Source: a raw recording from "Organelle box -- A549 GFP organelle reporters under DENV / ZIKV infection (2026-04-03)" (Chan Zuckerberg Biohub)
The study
Live A549 human lung adenocarcinoma cells, each well carrying one GFP-tagged organelle marker, were imaged in 3D every 6 h on a spinning-disk confocal. There were four conditions: two uninfected wells, one dengue-infected and one Zika-infected.

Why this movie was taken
It is an uninfected control, well B1, one of 18 uninfected fields with this marker (wells A1 and B1), for comparison with 8 dengue fields (C1) and 9 Zika fields (D1). It was not chosen for what it shows. Two grey panels show the same field. Left: GFP-tagged LAMP1, a lysosome marker, as a maximum projection that may not span the full cell depth, reduced in size and shown at gamma 0.7; the brightest parts can saturate. Right: label-free phase, one plane, reconstructed from brightfield. Scale 0.352 µm per pixel. There are only 4 frames, at 0, 6, 12 and 18 h after the first; cells can move, divide or detach unseen between them. Filming began a few hours after virus was added to the infected wells; this well received none. Contrast is fixed across the movies, with no correction for bleaching, drift or focus. Fields of one well may overlap and are not independent replicates.

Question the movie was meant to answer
Without virus, do LAMP1 signal, its distribution within cells, and cell shape, number or position change over 18 h, and if so how?

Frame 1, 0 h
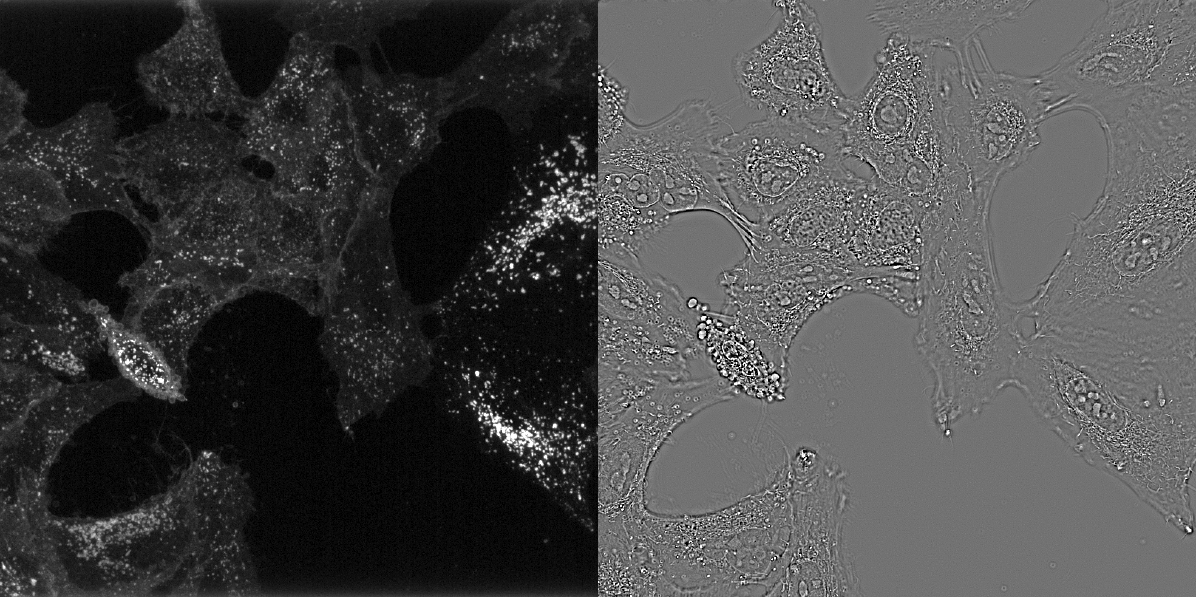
LAMP1 is a heavily glycosylated protein of the lysosomal limiting membrane. New copies leave the Golgi and reach late endosomes and lysosomes directly or by way of the plasma membrane, and motors then carry these organelles along microtubules between the cell centre and periphery. The puncta here therefore map the degradative compartment that receives endocytosed and autophagic cargo. With no virus added, this field asks how much that compartment, and the cells around it, change on their own over 18 h.

The A549 cells form a subconfluent, spread sheet with open gaps, and many touch neighbours through broad contacts or thin processes. Most carry small, scattered lysosomes over a faint haze with outlined cell edges, which probably reflects tagged LAMP1 in the secretory route and at the surface. The very large, flat cell or cells bordering the central gap differ: much brighter puncta crowd into two bands beside two nuclei, with little haze. Phase does not settle whether this is one binucleate cell or two. Higher tag expression or an enlarged lysosomal pool could each explain the brightness.

One small, spindle-shaped cell is bright throughout and packed with vesicles and surface blebs, so it is probably stressed or dying; cell thickness may add to its signal. Uninfected cells thus already vary widely at the start.

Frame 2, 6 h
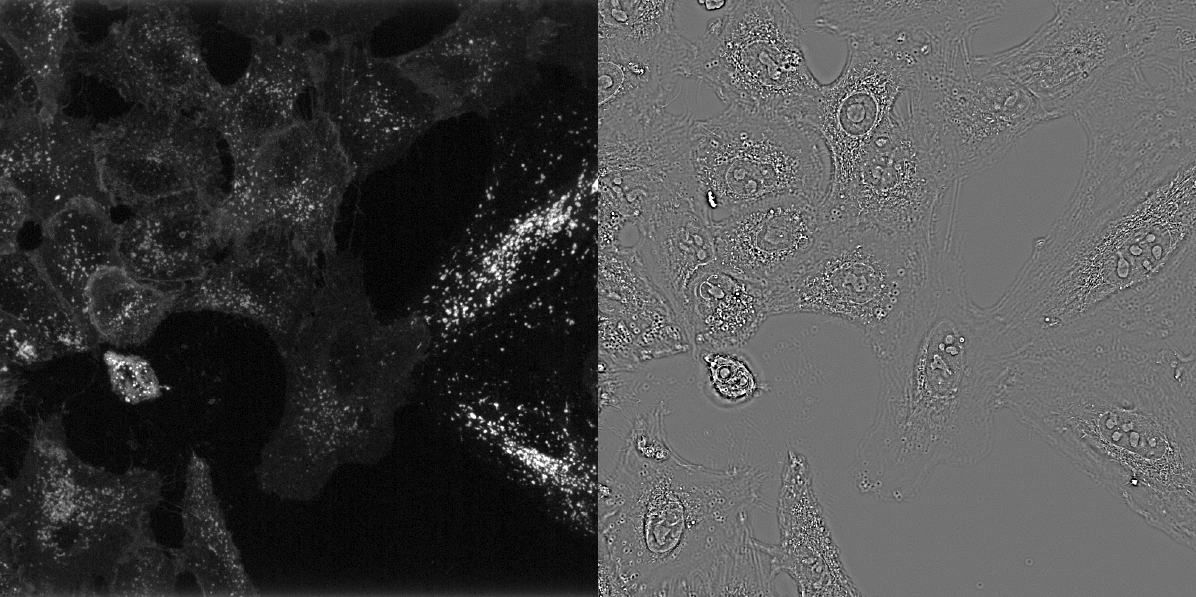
Without virus, the cells spread into open space and exchange contacts, while most keep a similar scatter of LAMP1-positive lysosomes. The cell left of the large bright pair has advanced into the central gap behind a broad, smooth lamella, its nucleus following by about 20 µm once stage drift is removed. Its puncta lie mostly ahead of the nucleus, centred about 15 µm toward the front, and only the outer margin is nearly empty. In other migrating cells the centrosome and Golgi turn toward the leading edge (PMC7593626), so lysosomes gathered near that microtubule hub would probably face forward too, while actin-driven protrusion outpaces their delivery to the rim.

At the lower left, the cell bridge arching round a gap is gone, leaving thin strands and tapered cells, so contacts there probably gave way under tension. Lysosomes there now cluster in a compact patch rather than along the gap edge, although cell identity is uncertain after 6 h.

The spindle-shaped cell, still bright, has shrunk to about half its footprint and lost most contacts and nearly all its blebs. Phase shows an oval nucleus with two round nucleoli, so it has not fragmented; reversible retraction under stress fits as well as decline toward death. The brightest lysosomes keep their two bands, and the upper one now fills a distinct, strap-like body, favouring two cells over one binucleate cell.

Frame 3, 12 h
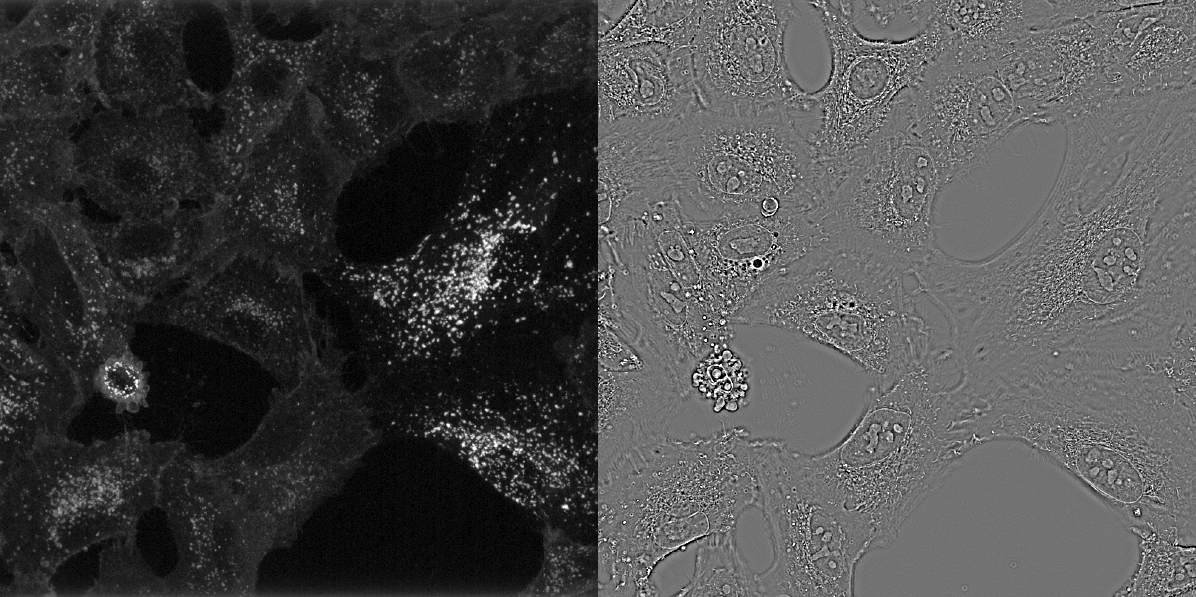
Uninfected cells keep migrating and making new contacts, enough to redistribute lysosomes without virus and to leave less open space. The cell that had spread a lamella into the central gap has carried its nucleus a further 30 µm or so toward the lower-left cells and now meets them, enclosing a smaller gap. The lower-left cells have also joined along edges that were open at 6 h, so new contacts can form within one interval. Another cell has appeared at the lower right edge, partly because the stage has drifted.

The upper bright cell has broadened toward its neighbours, and its strap of lysosomes has fanned out on that side of the nucleus. The lower group has also loosened and now surrounds its nucleus. Spreading probably reorganised the microtubules that carry these organelles; a flatter cell could also make the puncta look less crowded. Puncta across the field continue a modest dimming while the haze changes little, but bleaching or focus could explain that.

The shrunken cell, probably the same one, has rounded and blebs again, with LAMP1-positive lysosomes ringing a nucleus that still has its outline and two nucleoli. Blebbing that stopped and returned, around an intact nucleus, argues against advanced apoptosis and for a stressed, contractile cell. Other stressed cells have recovered from shrinkage and blebbing (PMC10329692), and no caspase or permeability marker tells which course this one is on.

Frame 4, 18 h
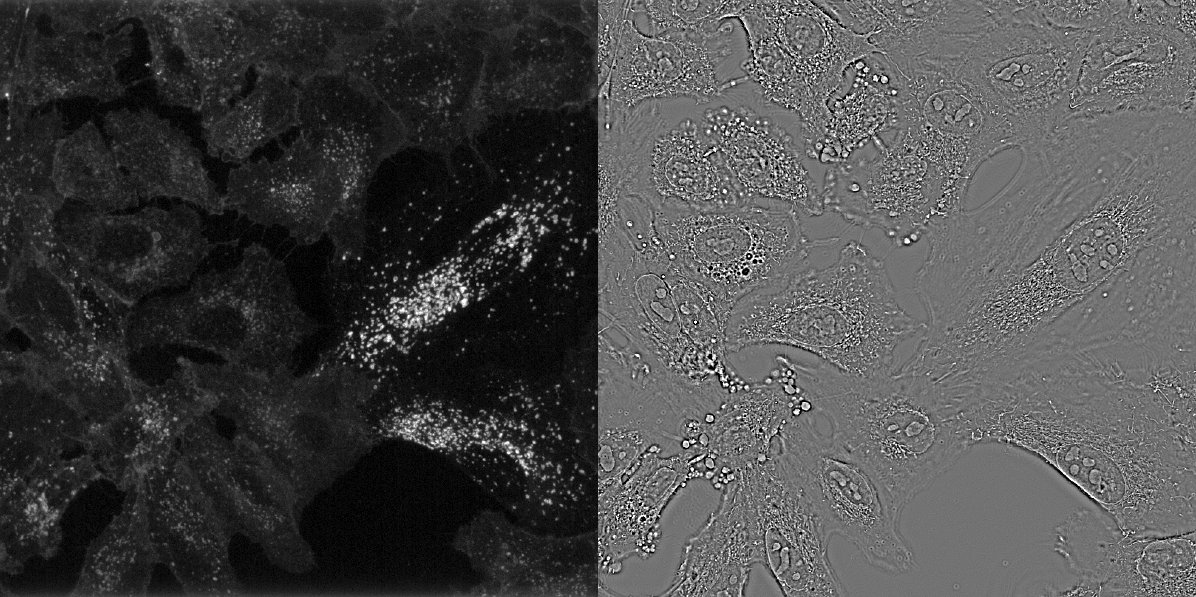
Uninfected cells are now pulling apart and blebbing in the upper left while closing gaps elsewhere. New clefts there are bridged by fine LAMP1-tagged threads, probably retraction fibres: membrane tethers left at old adhesions as actomyosin draws cell edges back. Blebs fringe several of these retracted cells, as raised cortical contractility would produce. Two small, abutting cells lie where one large cell was. Both carry its fine, dim LAMP1 pattern, so an unseen division is plausible but unproven.

The upper bright cell's lysosomes have regrouped from a fan into a dense strap along its long axis, but not into the 6 h arrangement. Then the strap ran alongside the nucleus; now its densest part is centred roughly 30 µm from the nucleus, toward the neighbouring cells, with smaller groups flanking the nucleus. The pool has thus shifted progressively to one side, perhaps with the centrosome and its microtubules. A thin sheet, with only scattered lysosomes, has filled most of the gap above it, probably because few microtubules carry lysosomes into so thin a region. The lower group now arches along one side of its nucleus.

The blebbing rosette is gone. Loose vesicles surround a spread cell nearby, with dimmer lysosomes and a visible nucleus. That cell could be the rosette re-spread or a neighbour lying among its remains, so its fate is unsettled. Marked shape, contact and lysosome changes therefore need no virus.

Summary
Lysosomes receive endocytic and autophagic cargo, and in other work microtubule motors position them while actin and adhesions shape the cell. Here LAMP1-GFP maps that compartment in uninfected A549 cells. At 0 h most cells carried sparse puncta over a faint haze, while two very large, flat cells, first read as possibly one, held dense bright bands beside their nuclei. By 6 h a neighbour had advanced into the central gap with its lysosomes ahead of its nucleus and only its margin empty, and a lower-left cell bridge had gone. By 12 h that neighbour had moved on and formed new contacts, and the upper bright cell's lysosomes had fanned out as it broadened. By 18 h they had regrouped into a strap displaced to one side of the nucleus, and clefts bridged by threads had opened among retracting, blebbing upper-left cells, while gaps elsewhere had narrowed. One bright, blebbing cell shrank and lost its blebs by 6 h, then rounded and blebbed again at 12 h around an intact nucleus. It was gone or re-spread at 18 h; its fate is unknown.

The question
Partly answered. Without virus, cell shape, position and contacts change clearly in every 6 h interval, and cells cover more of the same area, rising from about two-thirds to roughly nine-tenths by 18 h; three other uninfected fields also filled in. Lysosome distribution changes in single cells: the upper bright cell goes from strap (6 h) to fan (12 h) to a displaced strap (18 h), while most cells keep scattered or perinuclear puncta. The bright and dim cell classes persist throughout. Typical puncta contrast falls steadily, by about a quarter over 18 h, while the haze falls by only about a tenth. The same decline occurs in three other uninfected fields from both wells and, slightly less, in one dengue and one Zika field. It is therefore shared rather than special to this field; bleaching, focus or flattening could cause it. The brightest puncta dim too, since fewer saturate later. Cell number is unresolved: a rough count of nuclei rises from about 20 to the mid-20s, but cells cross the edge, the stage drifts about 17 µm, and one division is only plausible. One field cannot represent the well or show how infection differs.

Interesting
1. The two bright cells are large and flat with little LAMP1 haze (all frames). Their nuclei are at most at the upper end of the field's range, and prominent nucleoli are not special to them. Another field of this well has two compact cells with the same bright, low-haze pattern, so brightness need not come with size. Different tag expression or a heritable difference in LAMP1 sorting is therefore at least as likely as senescence or polyploidy. Confidence is low. DNA content, p21, SA-β-gal and endogenous LAMP1 staining would separate these.

2. Round droplets, the largest about 3 µm across, lie beside the nucleus of a left-central cell at 12 and 18 h, probably the same cell. The largest has no LAMP1 rim, but one or two smaller ones at the nuclear edge coincide with LAMP1-positive rings or spots. The cell may hold both lipid droplets or vacuoles and enlarged lysosomes or lamellar bodies, since A549 cells are alveolar type II-like. Confidence is low to moderate. Neutral-lipid dye, ABCA3 staining and full stacks would test this.

3. Several upper-left cells retracted and blebbed by 18 h. Raised contractility from light or medium stress could do this, which would matter for a control; ordinary migration could too, and scattered blebbing cells also appear in other uninfected fields, some already at 0 h. Confidence in the retraction is high, in its cause low. Compare fields imaged only at 18 h, replace the medium, or inhibit ROCK.

